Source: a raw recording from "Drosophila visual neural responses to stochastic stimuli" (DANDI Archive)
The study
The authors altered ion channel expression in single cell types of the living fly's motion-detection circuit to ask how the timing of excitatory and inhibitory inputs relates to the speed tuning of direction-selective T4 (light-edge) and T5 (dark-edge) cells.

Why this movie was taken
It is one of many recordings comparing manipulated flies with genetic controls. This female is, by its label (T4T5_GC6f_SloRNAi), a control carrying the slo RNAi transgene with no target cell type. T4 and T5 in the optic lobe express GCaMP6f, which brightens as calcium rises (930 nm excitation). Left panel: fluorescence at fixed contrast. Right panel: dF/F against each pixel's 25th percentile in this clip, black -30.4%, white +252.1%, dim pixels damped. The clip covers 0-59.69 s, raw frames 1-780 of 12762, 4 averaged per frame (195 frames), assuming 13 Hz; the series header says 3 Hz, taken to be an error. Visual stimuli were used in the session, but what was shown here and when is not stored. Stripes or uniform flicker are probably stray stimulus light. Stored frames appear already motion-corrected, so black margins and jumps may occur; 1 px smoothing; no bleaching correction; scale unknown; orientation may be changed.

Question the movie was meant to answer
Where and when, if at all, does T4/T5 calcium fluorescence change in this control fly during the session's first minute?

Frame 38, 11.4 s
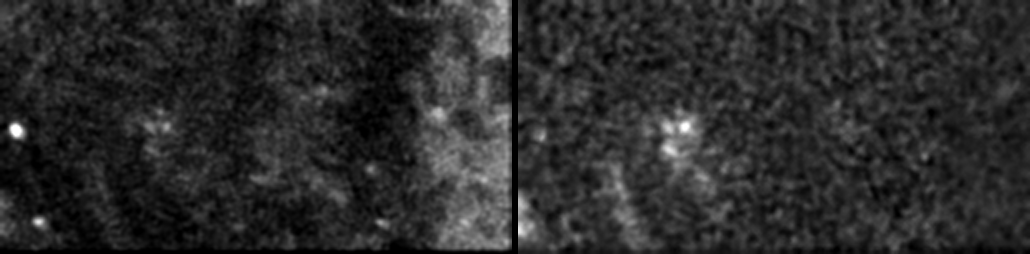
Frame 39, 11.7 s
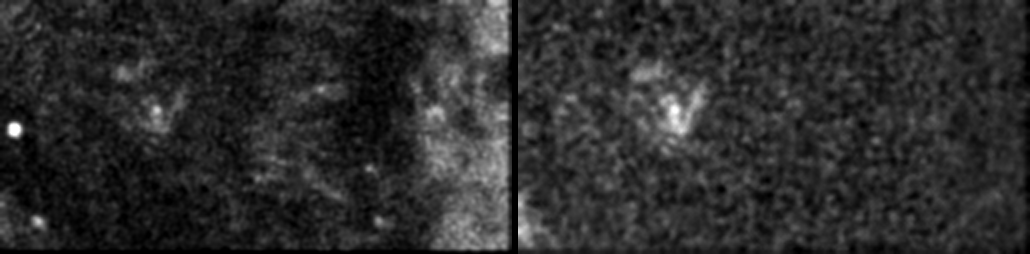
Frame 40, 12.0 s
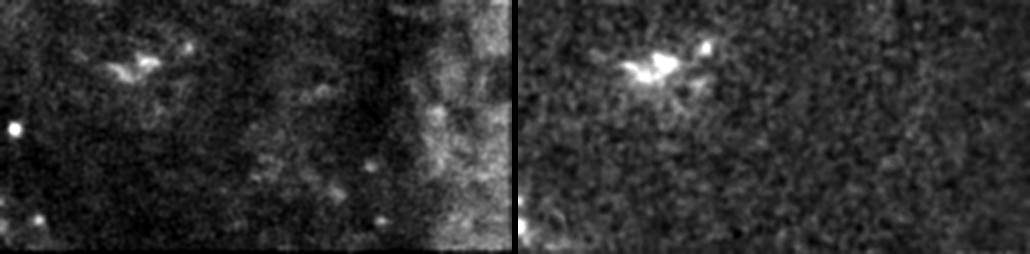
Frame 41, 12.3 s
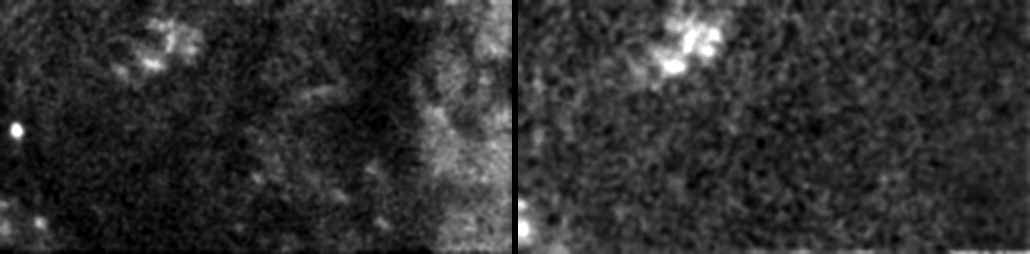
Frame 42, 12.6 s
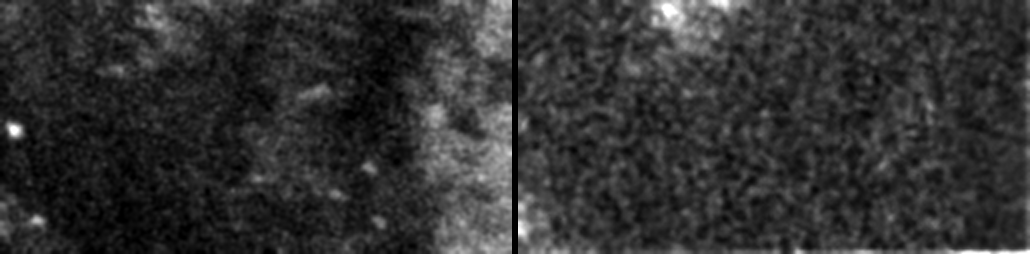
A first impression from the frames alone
Two adjacent strips carry calcium sweeps in opposite directions, and the first strip is reused when its direction returns. Frames: activity crosses away from the lower margin at 10.8-12.9 s, then back along a neighbouring strip at 33.5-35.4 s, and the first path restarts from 58.8 s. By the notes, about 17% of the second sweep's area was active in the first, while the final response shares about 80% of its area with the first. Known: oppositely tuned T4/T5 subtypes end in adjacent lobula plate layers. Inference: these are two such layers in a control fly, so the clip offers a within-plane direction contrast with little ambiguity from tissue sliding.

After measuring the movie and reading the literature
Opposite calcium sweeps in neighbouring fly brain strips
In one fly's visual brain, a wave of calcium ran one way along a thin strip, later the opposite way along the strip beside it, then started again on the first strip, as expected if these are the known neighbouring layers for opposite directions of visual motion, although neither the layers nor the stimulus were identified directly.

What could not be tested comes first. This clip has no stored stimulus, no layer marker and too few cycles to ask whether every pixel keeps its direction. The pattern is seen; the layers and the moving edge are inferred.

What is seen is clear. All 3 strong sweeps of this clip fit the first reader's account. From 11.0 to 12.9 s a patch of calcium moves from the lower to the upper margin; from about 33.5 to 35.4 s another moves back; from 59 s a third starts along the first path. The return lies nearer the dense band in 10 of 10 depth bands, by a median of 23 pixels. The third sweep puts 82-85% of its area on the first strip, and none of 473 shifted copies of its map did as well. Overlap of the first and return sweeps is 8-10%, below the reader's 17%, but this number alone proves little, because 28% of shifted maps overlapped as little. Each direction has only one complete strong sweep.

The tissue did not move enough to cause this: shifts were at most 0.35 pixel and structure was unchanged. Averaging four raw frames blurs the patch along its path but cannot displace the return sideways; both panels give the same overlaps. The excerpt does cut off the third sweep.

A near-uniform background, shared between six flies, rises around all 3 strong sweeps and falls around 2 weak events the reader missed. If it is stray screen light, the strong sweeps are light edges. Both opposed strips would then carry mainly T4, and a light-versus-dark split is unlikely.

Of 5 other flies, 2 show opposed sweeps on largely separate strips. In the Tm3 slo fly this survives stricter thresholds, although its widespread first event overlaps the opposite one by up to 34% and one offset comparison runs against it (2 of 6 bands). In the second control the offset holds in 27 of 28 bands but same-direction reuse does not survive strict thresholds. The other 3 do not show it clearly. Nothing here is a claim about all control flies.

Adjacent lobula-plate layers with opposite, retinotopic direction tuning are established. They would produce this picture, and I put that at about 87%. The nearest opened paper, PMC8769539, did this with known edges in 14 flies. What remains is one single-trial example in an unlabelled file, not new biology. The source paper could not be opened; only its abstract was read.

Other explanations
1. Tissue slide or focus change: about 2%. Shifts were at most 0.35 px against 23 px, structure was unchanged and the first strip came back. A purely local focus change in the dim neuropil cannot be fully excluded.
2. Strips separate light from dark edges (T4 from T5), not direction: about 3%. All 3 strong sweeps here come with rising stray light. In rec_15982489 the two down events of opposite inferred polarity overlap by 45-56% at Z>5 to 12. Edge polarity itself is inferred.
3. Different columns or patches of one layer responding by chance on each sweep: about 4%. Low overlap alone would allow it (28% of shifts), but 10 of 10 same-sign offsets and the third sweep's reuse speak against it.
4. Spontaneous wave: about 1%. Timing is shared with other flies.
5. Neurites of passage or arbours outside the lobula plate: about 3%. Thin lines at frames 38, 154 and 194 look like neurites but lie apart from the main strips.
6. Stray light itself: under 1%; it is near-uniform, the strips are local and moving.
7. Processing: averaging 4 raw frames (0.31 s) blurs the patch along its path and could hide fast detail, but cannot put return activity in a neighbouring strip. Both panels agree; 2.1% of strip-area pixels are clipped at black and none at white. One plane is imaged, not a projection. The clip's end cuts the third sweep short, so its full extent is unknown.

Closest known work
Nearest opened paper: PMC8769539 (passages). Same: GCaMP6f in T4/T5 terminals, moving ON and OFF edges, layer-specific directions (C up, D down), retinotopic terminals. Differs: known stimuli, 3,537 units, 14 flies. Nothing is left as new here except a worked single example in an unlabelled raw file.
- PMC7069908 (review, passages): reports Maisak et al. 2013, one cardinal direction per layer, opposite directions in adjacent layers, T4 ON and T5 OFF. Differs in using gratings for the layer map.
- PMC5047565 (passages): direction-specific sublayers of T4/T5 terminals; GCaMP5, gratings or bars.
- PMC13211874 (passages): T4/T5 pixels assigned to layers A-D, direction selectivity per layer.
- PMC5582866 (not opened; abstract): four subtypes, four directions.

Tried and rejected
Run: drift, focus, quiet-frame correlation, shift null for overlap, quiet-window area, dF/F-panel replication, clipping, stray light. Came out against or neutral:
- Shift null for opposed-sweep overlap, 28% as low.
- rec_15982875: opposed overlap 6-22% at Z>5, but same-direction overlap 60% (up pair) and 35% (down pair), falling to 23% and 9% at Z>8 and to 0% at Z>12, where one opposed pair reaches 30%. Offset sign as expected in 27 of 28 bands over four opposed pairs.
- rec_15982489: first up event, widespread, overlaps down events by 25-34% at Z>5; later up events overlap them by 4-11%. Offset sign as expected in 14 of 19 bands for the frame 76-83 event, but in only 2 of 6 for the frame 107-115 event against the restart; neurites outside the strip may contribute.
- rec_15982497: no directional order in 4 of 5 events. rec_15982396: events run mainly along x and overlap by 39-51%. rec_15982465: few usable events.
The saturated landmark was not used as a focus gauge.
Not runnable: many-cycle repeats, stimulus directions, layer markers.

